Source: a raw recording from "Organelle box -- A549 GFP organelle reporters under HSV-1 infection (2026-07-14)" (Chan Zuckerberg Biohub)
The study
Live A549 human lung adenocarcinoma cells, each well carrying one GFP-tagged organelle marker, are left uninfected or infected with mCherry-tagged herpes simplex virus 1 at MOI 3 and imaged every 3 h on a spinning-disk confocal.

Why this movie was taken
It is one of 18 uninfected control fields (wells A3, B3) for this marker, to compare with 32 infected fields (wells C3, D3); it was not chosen for what it shows. Well A3. Top left: GFP-tagged ATG101, listed as marking autophagosome formation sites; the archive's name is doubtful, since the pattern matches EDC4 (P-bodies) on its other plates and two lines may have been swapped. Top right: label-free phase, one plane. Bottom left: viral mCherry channel, one plane; no virus was added here. Bottom right: Hoechst (DNA), one plane. Seven frames, 0 to 18 h after virus was added to the infected wells; 0.351 µm per pixel. GFP is a maximum projection that may not span the cells' depth. Fluorescence is reduced in size, with gamma 0.7 and fixed contrast; bright parts can saturate. Bleaching, drift and focus are uncorrected. Cells can move, divide or detach unseen between frames.

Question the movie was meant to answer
Without infection, how do the GFP pattern, cell shape and nuclei look over 18 h, and does any of it change?

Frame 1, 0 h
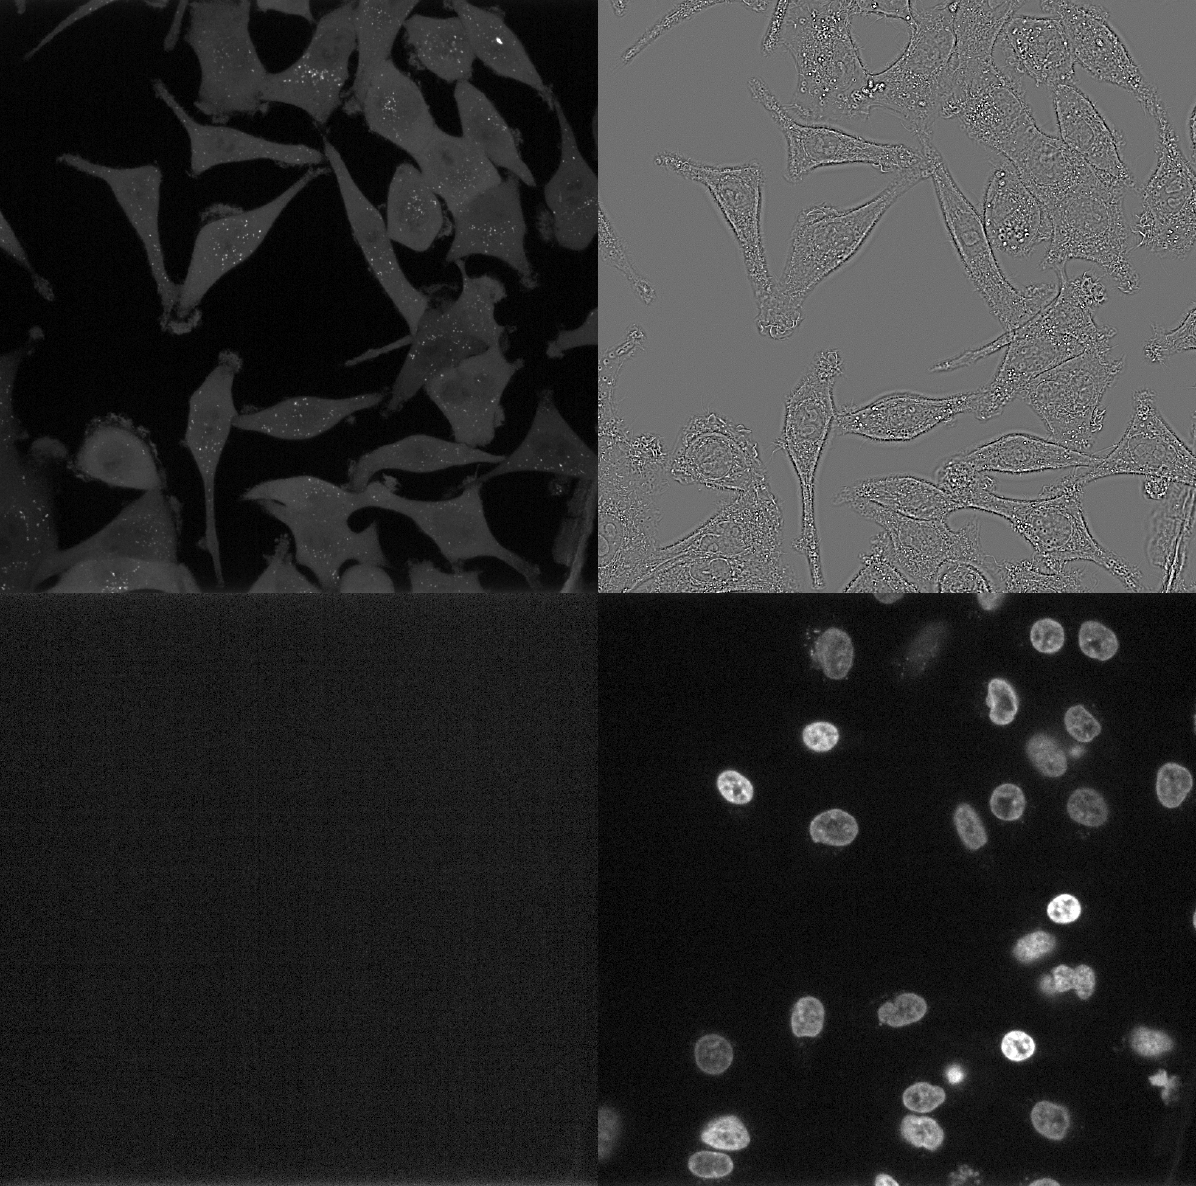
These uninfected A549 cells are an epithelial-derived tumour line growing below confluence: some touch in clusters, while others stretch into spindles with long tails across bare substrate, a shape typical of attached, possibly migrating cells. The GFP protein lies mostly diffuse through each cell, with small scattered puncta that vary in number between neighbours.

If the label is ATG101, it belongs to the ULK1 complex, which starts autophagy. In other fed cells, mTORC1 restrains that complex, and puncta form briefly where autophagosomes begin. If the lines were swapped and this is EDC4, the puncta are P-bodies, condensates of mRNA and decapping factors that persist in unstressed cells. This frame cannot decide between them, nor can puncta alone measure autophagic flux or mRNA decay.

Most nuclei are intact ovals with textured chromatin. Brighter, compact nuclei probably reflect differences in DNA content, compaction or dye uptake, and one spread cell has a lobed nucleus, not unusual in a tumour line. A few small, dense DNA clumps near granular, rounded material may be dying cells. The mCherry channel shows only background, as expected without virus.

The experiment asks what HSV-1 changes; this field supplies the baseline, showing how far puncta, shape and nuclei drift on their own.

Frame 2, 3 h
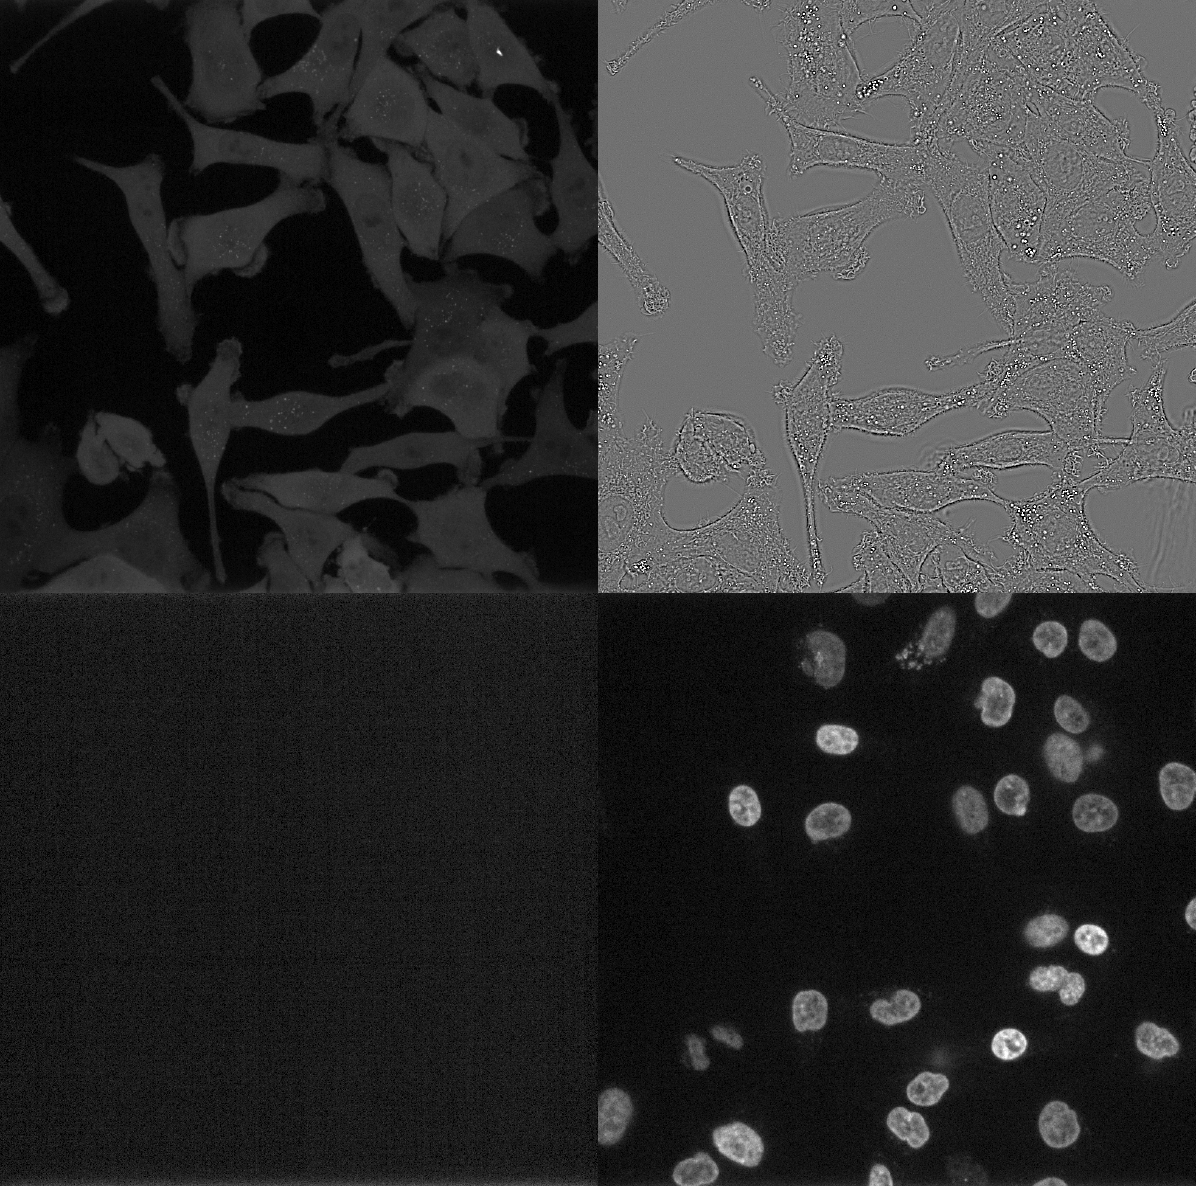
One cell in the lower-left group has divided. At 0 h it had a single round nucleus, but by 3 h a cleft separates two daughters, each with a small nucleus about twice as long as wide. Mitosis itself fell between frames, and the narrow nuclei suggest that division finished recently. The uninfected population is therefore still cycling.

Other cells keep remodelling their edges. The vacuole-rich cell in the upper cluster has flattened against its neighbours, and several spindles have broadened, probably through actin-driven protrusion and adhesion.

GFP puncta have thinned out across the field, falling by more than half per cell area, while the diffuse protein is only about a fifth dimmer. Two other uninfected fields, one in another well, show a similar early fall, so it belongs to the culture or its imaging rather than to a few cells. ATG101 leaving initiation sites or P-bodies dispersing could do this, perhaps as cells settle after handling, but focus or bleaching could contribute, so this is not yet evidence of lower autophagy or altered mRNA storage.

The lobed nucleus noted earlier now looks more like two touching nuclei, perhaps in one binucleate cell. Hoechst-positive granules beside one upper nucleus could be dye in lysosomes or engulfed DNA.

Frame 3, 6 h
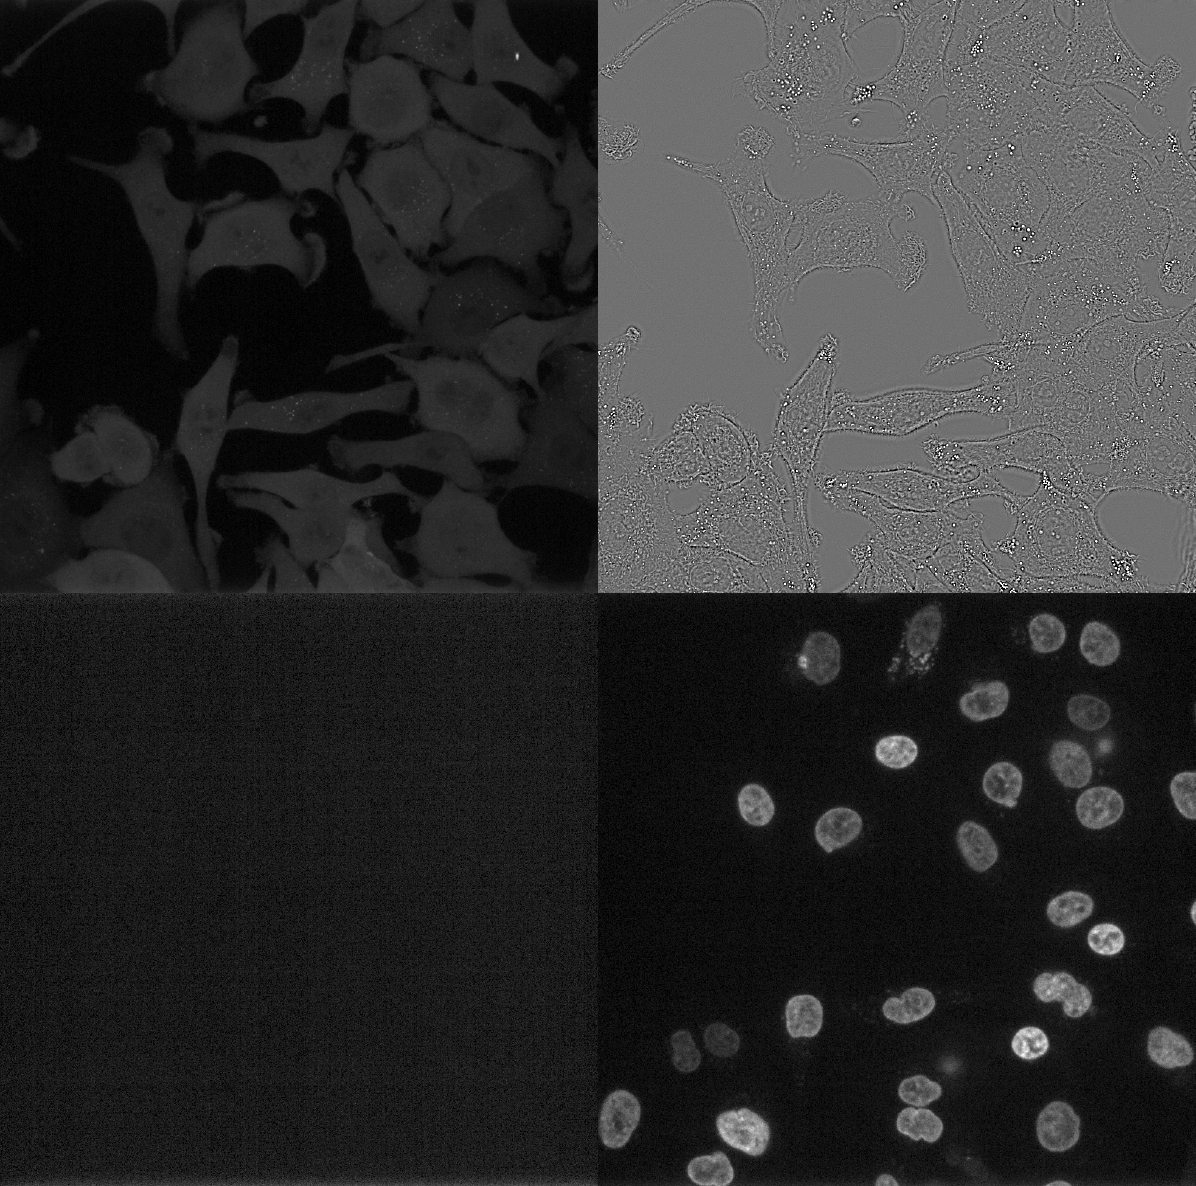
The two daughters have moved further into interphase: their narrow nuclei are now larger and rounder, though one remains indented. This fits nuclear import and chromatin decondensation in early G1, and the daughters still sit pressed together.

Migration is now clearer. The spindle cell near the upper cluster has withdrawn its long tail, and its nucleus has advanced about 21 µm toward the cluster, well beyond the shifts of a few micrometres in most other nuclei. Actomyosin contraction at the rear probably drives this. Nearby cells have formed granular, rounded lobes at their ends, probably ruffling protrusions, and the spindle at the left edge has largely left the field.

The suspected binucleate cell now shows continuous lobes, favouring one multilobed nucleus after all. The Hoechst granules have redistributed around an intact nucleus, which fits mobile lysosomes better than that cell dying.

Puncta persist in some cells but look sparser in others, including the horizontal lower spindle. The diffuse GFP has also dimmed by about a fifth since 3 h, so part of this fading is shared by the whole protein pool, through imaging or lower GFP level, and is not specific loss of puncta.

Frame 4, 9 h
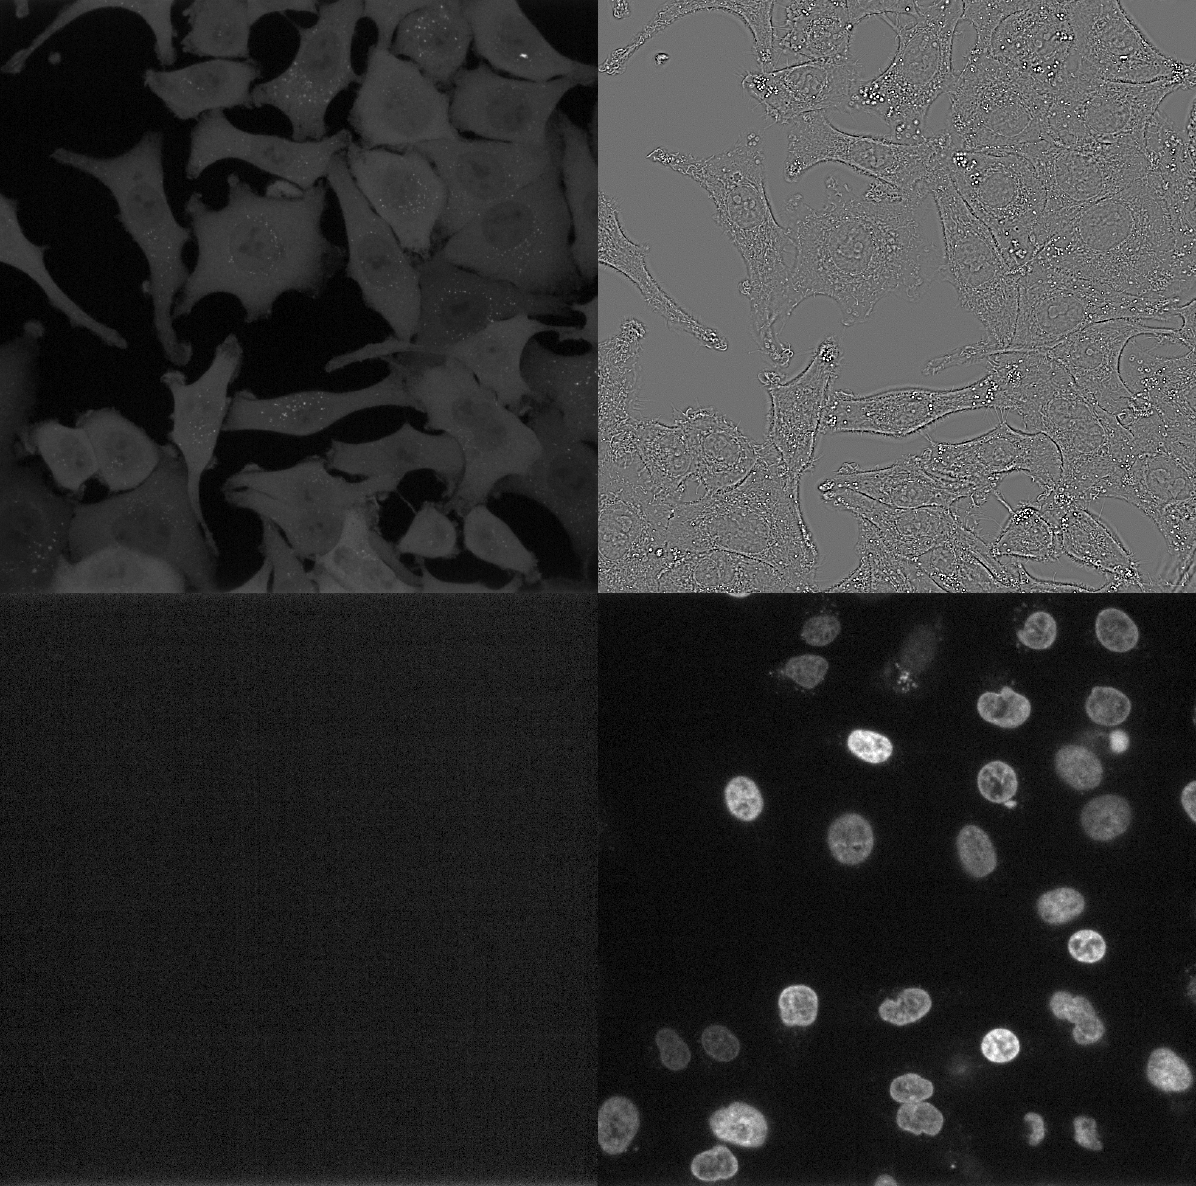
Two more cells have divided, so this uninfected population is still cycling. In the lower right, one large nucleus has given way to two small, curved nuclei in separate, compact cells, probably soon after mitosis. The upper-left pair has rounder nuclei in cells already spread, suggesting an earlier division within this interval. Hoechst-positive granules lie around both upper daughters; if these are lysosomes, they were probably partitioned between them.

The central cell has replaced its rounded end lobe with a broad, many-pointed outline, and its nucleus has grown from about 210 to 260 µm² and become rounder. Actin-driven spreading onto bare substrate, with adhesions holding the corners, would explain the outline. The lower-left daughters have also spread but still share a border, and the left-edge spindle has pushed its body back into the field.

Puncta look brighter again in several upper cells and the lower spindle, but the diffuse GFP has risen with them, by almost half, back near its 0 h level. Relative to that background, puncta are only slightly more frequent than at 6 h. The shared recovery rules out bleaching alone and points to imaging conditions or total GFP more than to new assembly. The dimmer upper nucleus and brighter dense DNA clump may reflect focus, so neither shows new death.

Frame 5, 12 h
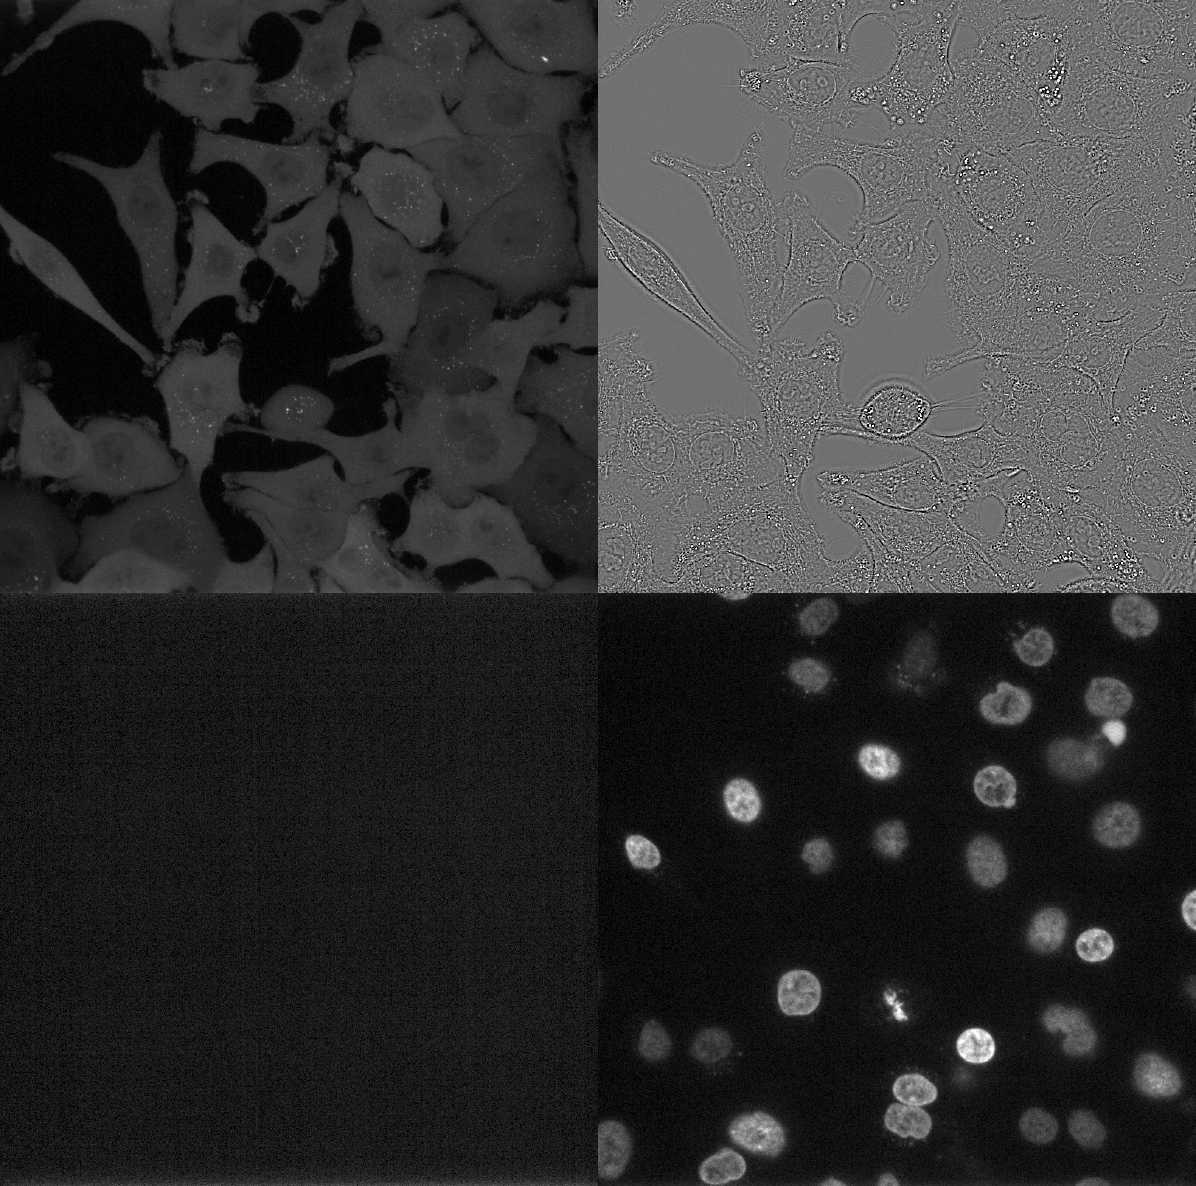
Division now dominates the centre of the field. The broad cell that spread by 9 h has become two pointed daughters, their nuclei each less than half the parent's area, still touching at a narrow junction. Its larger 9 h nucleus may therefore have reflected growth before mitosis as well as spreading.

The horizontal lower spindle is in mitosis: it has rounded up, its indented nucleus is replaced by a dense, irregular chromatin bar, and thin retraction fibres still tether it to the substrate. This fits prometaphase or metaphase, with chromosomes perhaps not fully aligned, better than apoptosis. Bright GFP puncta remain in this cell. In other human cells P-bodies disassemble in mitosis (PMC3534667) and new ATG13 initiation sites are repressed (PMC7138195), so these puncta are unexpected for either marker and do not settle the label; rounding may also crowd them in projection.

The lower-right daughters have reflattened with larger, rounder nuclei, as expected in G1. The left-edge spindle has moved further into the field, its nucleus now visible.

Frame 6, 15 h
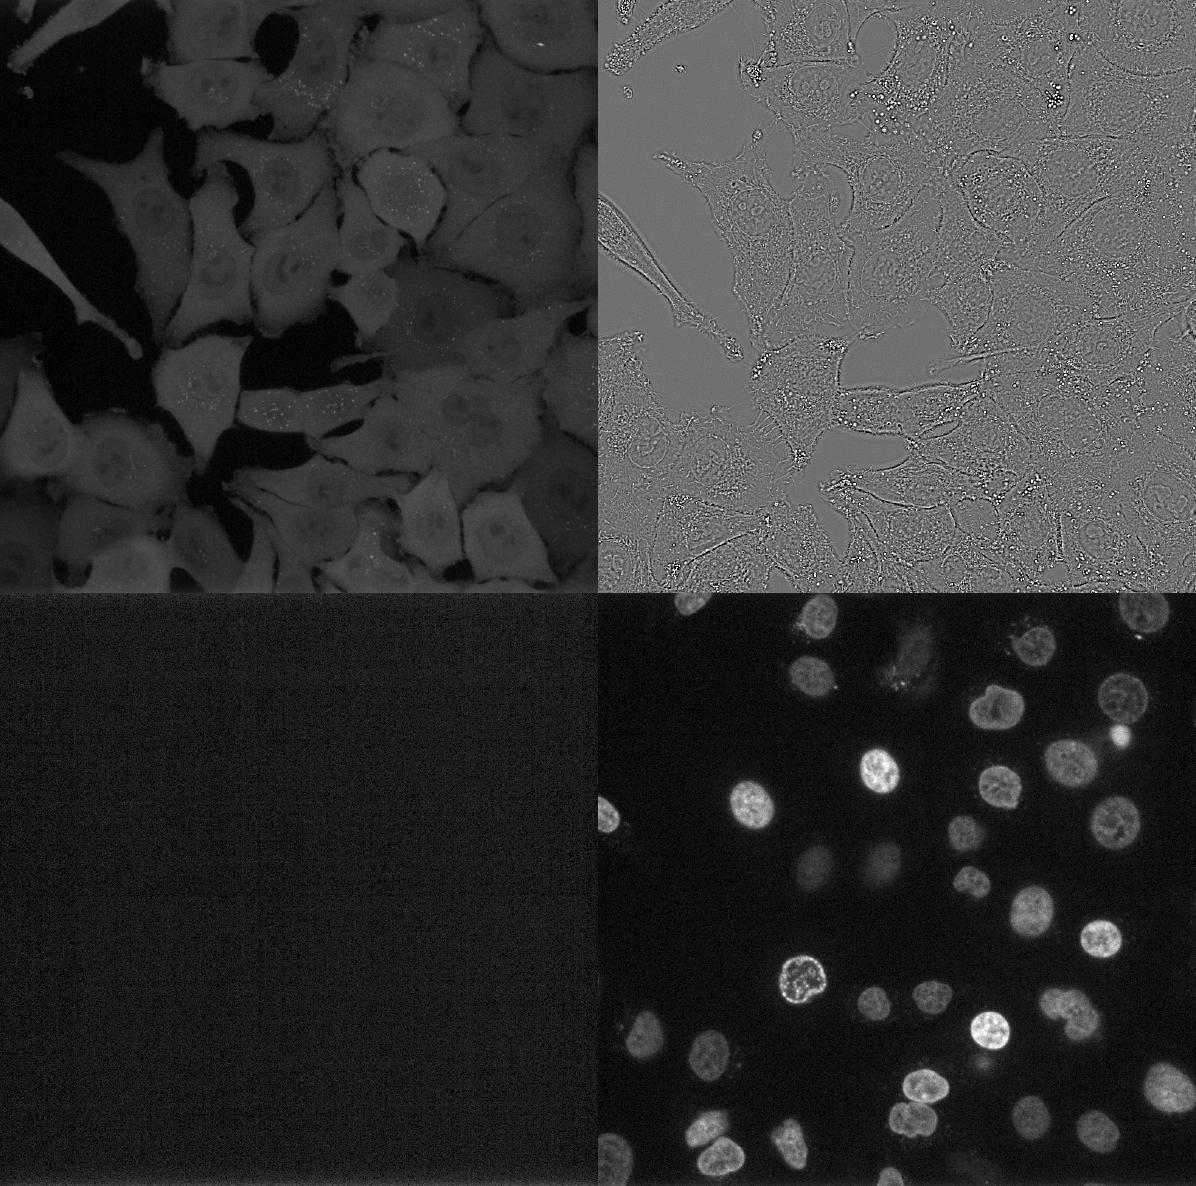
The rounded mitotic cell has completed chromosome segregation: its chromatin bar has become two small nuclei in a reflattened, elongated body, where only a faint seam and a shallow notch mark the boundary between daughters. That outcome supports mitosis over apoptosis. Puncta are plentiful on both sides of the seam, so they were either kept through division or rebuilt within 3 h.

Next to it, another cell is probably in prophase. Its chromatin has condensed into bright threads and grains, many along a still-rounded nuclear boundary, while the cell remains spread. Early apoptosis could also marginate chromatin, but the cell shows no shrinkage or blebbing.

Two more single nuclei have each given way to a smaller pair, one right of the central daughters and one in the lower-left group. The lower-left parent was large and Hoechst-bright, and its daughters' summed signal in this plane nearly equals it, as expected when replicated DNA is shared out. The central daughters have separated and spread side by side. Division and spreading are thus narrowing the bare gaps, while the left-edge spindle moves outward again, pulling its tail off a neighbour.

